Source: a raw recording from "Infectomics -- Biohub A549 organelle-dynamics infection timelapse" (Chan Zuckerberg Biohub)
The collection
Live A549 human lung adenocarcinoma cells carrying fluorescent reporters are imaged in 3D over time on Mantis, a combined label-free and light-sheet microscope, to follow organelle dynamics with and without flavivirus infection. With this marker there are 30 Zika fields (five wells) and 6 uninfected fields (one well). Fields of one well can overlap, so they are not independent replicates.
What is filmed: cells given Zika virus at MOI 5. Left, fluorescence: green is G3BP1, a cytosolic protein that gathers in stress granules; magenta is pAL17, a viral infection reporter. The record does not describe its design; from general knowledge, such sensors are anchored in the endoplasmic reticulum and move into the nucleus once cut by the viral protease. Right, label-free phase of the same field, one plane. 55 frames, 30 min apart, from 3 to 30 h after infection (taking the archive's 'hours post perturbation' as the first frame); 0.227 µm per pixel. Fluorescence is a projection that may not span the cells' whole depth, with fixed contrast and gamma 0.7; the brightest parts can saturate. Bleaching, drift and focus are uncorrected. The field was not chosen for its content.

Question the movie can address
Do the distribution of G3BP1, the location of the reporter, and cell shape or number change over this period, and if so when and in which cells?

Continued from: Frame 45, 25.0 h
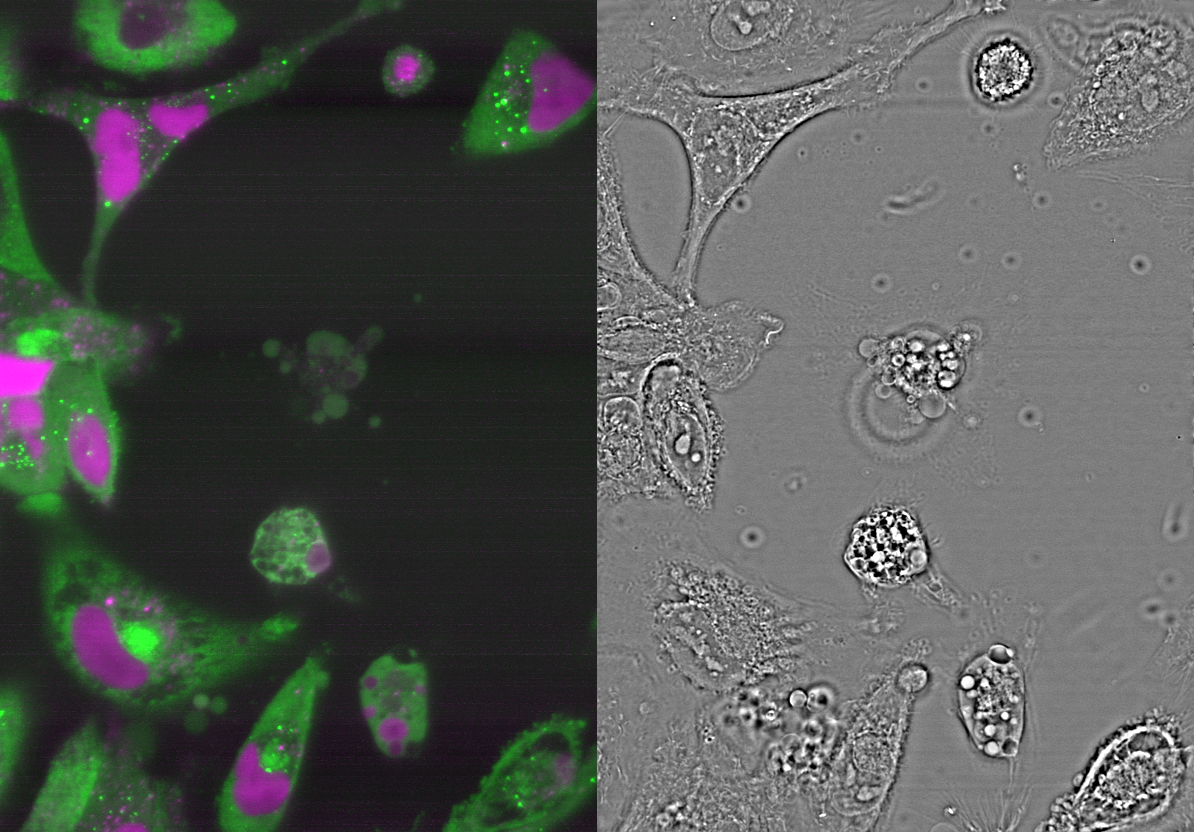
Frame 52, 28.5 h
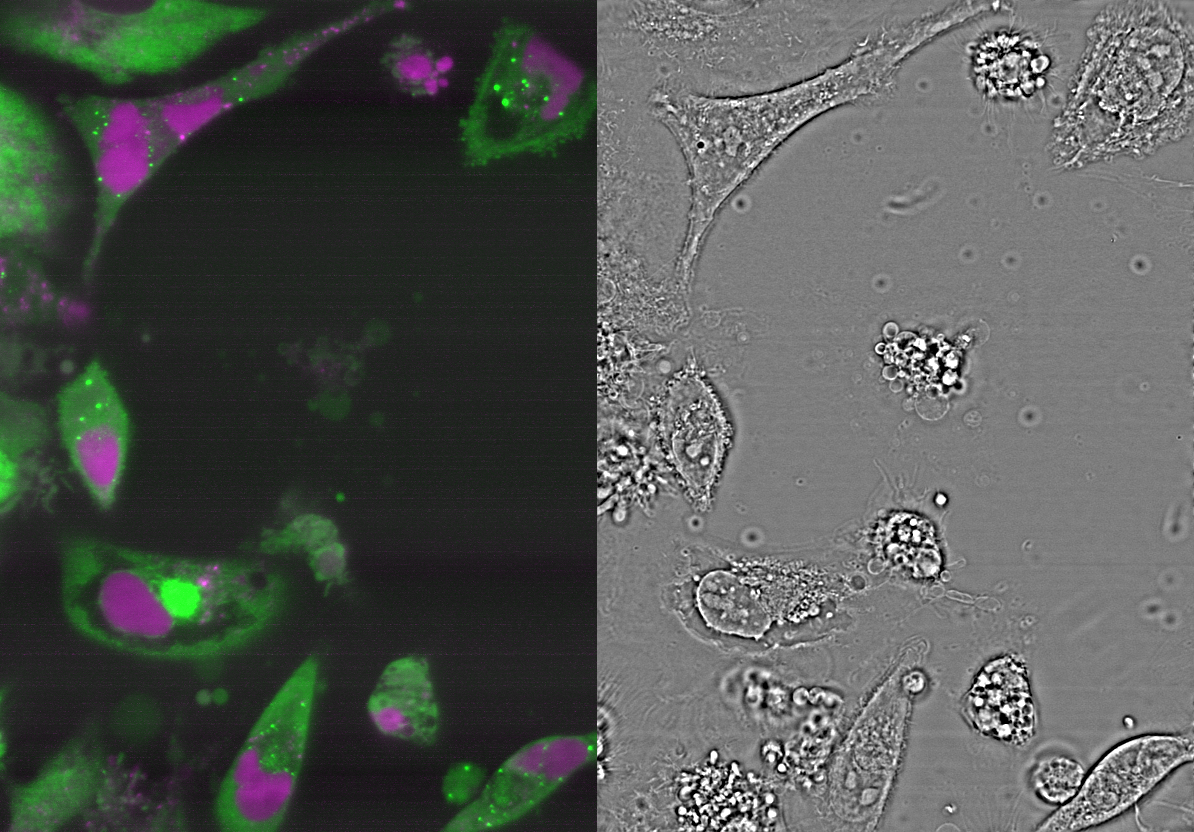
Surviving cells now handle G3BP1 in opposite ways while death continues around them. In the large left cell, the G3BP1 mass against the kidney-shaped nucleus grows to about 135 µm² by 27.0 h, then shrinks a little. G3BP1-poor patches spread from 25.5 h and by 26.0–27.0 h join into a zone around nucleus and mass, leaving a cytoplasmic rim. The zone could be swollen ER or a thinned, reorganised region. The spindle cell below loses its similar mass by about 27.0 h but keeps scattered foci, so this assembly is reversible and need not herald death.

The large left cell also reaches the upper daughter's corpse at 26.0–27.0 h, then withdraws. The corpse shrinks, and the retracting process carries a round G3BP1-free vacuole. Partial engulfment is possible, but no uptake is seen.

At the left edge, the cell with the brightest nuclear reporter collapses by 25.5 h, probably dying, and leaves retraction fibres. One lower-left cell is a blebbing corpse by 26.0 h, and the focus-rich left-edge cell collapses by 28.0 h; its diamond-shaped neighbour survives. In the top cell's corpse the reporter splits into lobes, consistent with nuclear fragmentation. The lower-right cell loses its perinuclear space and elongates by 28.0 h, another reversal.

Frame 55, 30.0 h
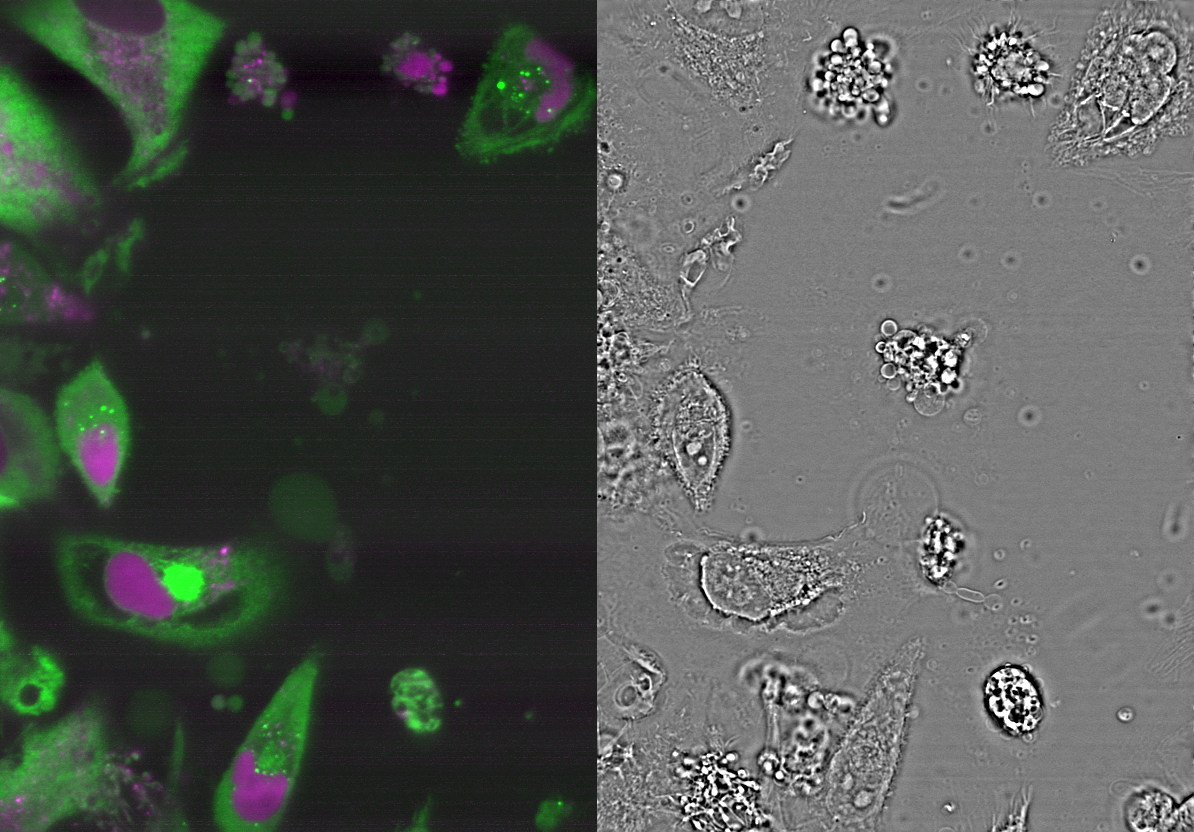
The upper-left cell finally dies, fast and apoptosis-like, about 17 h after its nuclear reporter had clearly risen. It is still stretched at 29.0 h; by 29.5 h it is a cluster of blebs, which has shifted by 30.0 h and has probably detached. Its unequal nuclei collapse together, as expected if the earlier division had regressed to one multinucleate cell. Neighbours quickly spread into the vacated space. The upper one has a nucleus with little reporter, so it may be uninfected or at an earlier stage.

The upper daughter's corpse loses most of its G3BP1 by 29.0 h as a large, smooth bubble about 14 µm wide appears beside it. The bubble holds dilute G3BP1 through 30.0 h, suggesting an osmotically swollen bleb with an intact membrane. The lower daughter's corpse condenses and loses its nuclear reporter by 29.5 h but keeps G3BP1.

The large left cell survives with its G3BP1 mass. Its G3BP1-poor zone resolves into round vacuoles at 29.5 h, then looks continuous, favouring fusing fluid-filled compartments over thinned cytoplasm. Foci persist in other survivors, so condensation alone does not predict prompt death.

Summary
These A549 cells spend the first eight hours crawling, ruffling and dividing, with G3BP1 dissolved in the cytosol and pAL17 mainly perinuclear. One cell divides cleanly at 6–7 h. The infected culture then changes in overlapping steps. Nuclear reporter rises gradually from about 8–9.5 h in the lower pair, the upper daughter and the left-edge sister, and from about 10–11 h in the central cell, which more than doubles by 14 h. This fits viral protease cutting the sensor. G3BP1-free vacuoles swell in the two daughters from 12.5 h and in the central cell by 17.5 h, sometimes reversing. G3BP1 spots appear from about 10 h and become convincing foci from 14.5 h, probably as stalled translation releases mRNA that condenses with it. From 20 h cells shrink, bleb and fragment, and some corpses later lose their contents, consistent with apoptosis-like death and then secondary necrosis. Several cells survive to 30 h, some still carrying foci. The order varies between cells, so the movie shows no single fixed pathway from infection to death.

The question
The movie and its sister fields answer mostly yes. G3BP1 goes from diffuse (3.0–8.0 h) to foci or larger masses in many, but not all, cells (19.5 and 30.0 h). Reporter shifts towards nuclei: the median nuclear-to-perinuclear ratio climbs from about 1 at 5.5 h to above 6 at 19.5 h, strongest in the central, lower left-hand and upper-left cells, while the uppermost left cell's nucleus stays reporter-poor. Shape changes through vacuolation (12.5–19.5 h) and blebbing (20–30 h). Division adds a cell by 7.0 h and later deaths remove live cells, though migration across the field edges prevents an exact count. In three fields of the one uninfected well that ratio stays between about 0.8 and 1.6, G3BP1 stays largely diffuse, cells keep dividing and corpses are rare. Zika fields in two other wells repeat the nuclear shift, foci and blebbing. Infection is therefore the likely cause, but with one control well, no viral antigen and no record of the sensor's design, infection of each cell and cleavage remain inferences.

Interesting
1. The large left cell holds a G3BP1 mass against its indented nucleus, evident at 19.5 h and larger at 30.0 h, yet survives. The spindle cell, the right-hand member of the lower pair, forms one by 12.5 h, disperses it at 20.0 h, regathers it by 25.0 h and loses it again by 27.0 h. It could be a giant stress granule or G3BP1 gathered at a viral replication site: Zika replication vesicles cluster on one side of the nucleus in A549 cells (PMC13288479), and G3BP1 localises with them in Huh7 cells (PMC6613768). The mass is certain, its identity is not. Staining for eIF3, double-stranded RNA and NS3, plus cycloheximide, which dissolves classical granules, would separate these.

2. Vacuolation reverses in several cells, and the left-hand cell of the lower pair dies with only narrow clefts. Swelling may be a separate stress from the death programme. I am fairly sure of the reversals but not of the link. ER and macropinosome markers, with a caspase reporter and inhibitor, would test it.

3. The upper-left cell enters mitosis near 15 h and splits unequally, its nuclei measuring about 150 and 35 µm² at 17.5 h. The two bodies are separate at 18.0 h, show no boundary by 19.5 h, and collapse together at 29.5 h. Cytokinesis probably regressed, possibly through infection, although multinucleate cells also occur in the uninfected fields. Confidence is moderate. A membrane marker and binucleation counts in infected and uninfected wells would test it.

